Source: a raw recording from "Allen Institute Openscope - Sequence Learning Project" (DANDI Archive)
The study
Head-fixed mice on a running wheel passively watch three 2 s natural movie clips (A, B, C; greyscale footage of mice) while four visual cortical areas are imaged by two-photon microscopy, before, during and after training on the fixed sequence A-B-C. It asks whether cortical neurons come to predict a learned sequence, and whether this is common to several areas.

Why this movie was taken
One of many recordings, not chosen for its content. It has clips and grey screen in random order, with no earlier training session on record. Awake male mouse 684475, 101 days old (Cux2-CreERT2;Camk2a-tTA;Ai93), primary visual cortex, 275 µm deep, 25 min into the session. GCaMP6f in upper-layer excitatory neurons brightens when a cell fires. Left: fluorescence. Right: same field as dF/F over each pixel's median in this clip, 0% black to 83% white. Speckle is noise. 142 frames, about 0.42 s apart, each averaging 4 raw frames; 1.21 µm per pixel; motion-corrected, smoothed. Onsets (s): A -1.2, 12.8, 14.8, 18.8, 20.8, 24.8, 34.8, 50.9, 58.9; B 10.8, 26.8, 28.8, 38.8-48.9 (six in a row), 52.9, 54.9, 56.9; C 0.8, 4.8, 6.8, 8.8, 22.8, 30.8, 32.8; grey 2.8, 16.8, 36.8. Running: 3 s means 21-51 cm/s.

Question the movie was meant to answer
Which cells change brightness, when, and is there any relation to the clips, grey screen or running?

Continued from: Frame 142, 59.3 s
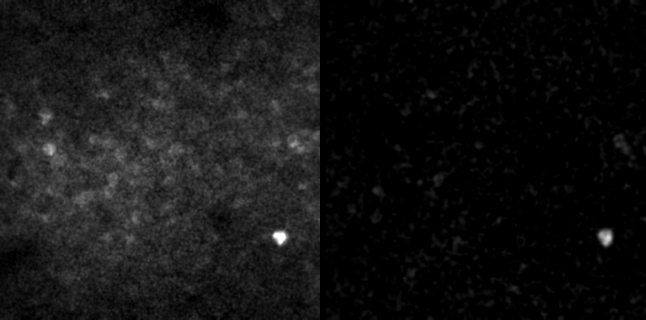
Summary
Layer 2/3 to upper layer 4 excitatory neurons combine thalamic and local visual input with inhibition, feedback and running-related modulation, and GCaMP6f reports their recent firing. Throughout, small, changing sets of neurons fired, about three strongly raised somata per frame and at most ten, typically for about a second. Clip restarts never evoked a strong shared response; cells joined at staggered moments (5.9–6.3 s, 10.9–12.2 s), as expected if successive features drive different cells. Grey screen brought near-silence around 4–5 s and at 38.7 s, but one soma jumped in grey around 17.2 s. Some cells returned at one moment of one clip. A lower-central soma rose at the end of clip B in 11 of 12 showings, from 12.6 to 58.8 s. A soma near the far edge rose 0.4–0.6 s into clip A in five showings in a row (19.3, 21.4, 25.2, 35.3, 51.3 s). Firing spread about 1 s into B at 45.8 and 47.9 s and more broadly at 50.4 s, then partly recurred at 58.0–58.4 s. Most responses varied in strength or failed on some showings. By 59.3 s, only the persistently bright soma was strongly raised.

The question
The movie shows clearly which cells brighten and when, as 12.2, 45.8 and 59.3 s illustrate, and it shows a relation to the clips. Across the field, the pattern of active cells was more alike at the same moment of the same clip than at other moments, even for showings more than 6 s apart. Shuffling the clip labels abolished this; the evidence is strong for A and B (p < 0.001) and weaker for C (p about 0.01). Since the showings were irregularly spaced, an intrinsic 2 s rhythm cannot explain it. Individual cells were rarely exclusive: the early-A soma also fired in B at 28.2 s, and the neuron that dominated at 8.4 s leaned toward late clip C (10.1, 32.4, 34.5 s) but also fired in A and B. Sparse episodes with precise timing and varying gain are known from other V1 recordings of natural movies [PMC8397750]. Grey often accompanied quiet, but only three periods were sampled. The number of active cells did not follow running speed (rank correlation −0.14 over twenty 3 s means); running versus rest remains untested, because the mouse never stopped.

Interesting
1. One neuron lit several dendrites with its soma at 8.4 s, and most of the dendritic signal was gone 0.4 s later; both returned at 10.1–10.5 s. Back-propagating spikes with faster calcium clearance in thin processes could explain this; a dendritic spike is another possibility. I am fairly sure of the event, unsure of the cause. Faster imaging of soma and dendrites, with targeted electrical recording, would separate them.

2. The diffuse background rose mid-clip in all 12 showings of B (for example 28.2, 39.9, 42.0, 45.8, 47.9 s), by about 2–3%, with no such consistent rise in A, C or grey. It grew more where tissue was brighter, which argues against stray screen light, and the persistently bright soma did not dim in step, which gives no support to a focal shift. Another V1 recording from this mouse, a week later and standing still, shows the same rise in all six B showings, while one from area AM does not show it clearly. Shared neuropil input is likely, since V1 neuropil is known to follow visual stimuli more reliably than single somata [PMC5519560]. My confidence is fairly high. Simultaneous imaging of a calcium-insensitive red marker, with the screen shielded, would test it.

3. The lower-central soma kept its moment at the end of clip B while its size varied about sixfold between responses (for example 30.7, 46.7, 48.8, 56.7 s). The clip may set when it fires and cortical state or adaptation how much. I am fairly sure of the timing, unsure of the cause of the variation. Many randomised repeats, with pupil and running recorded, would test this.

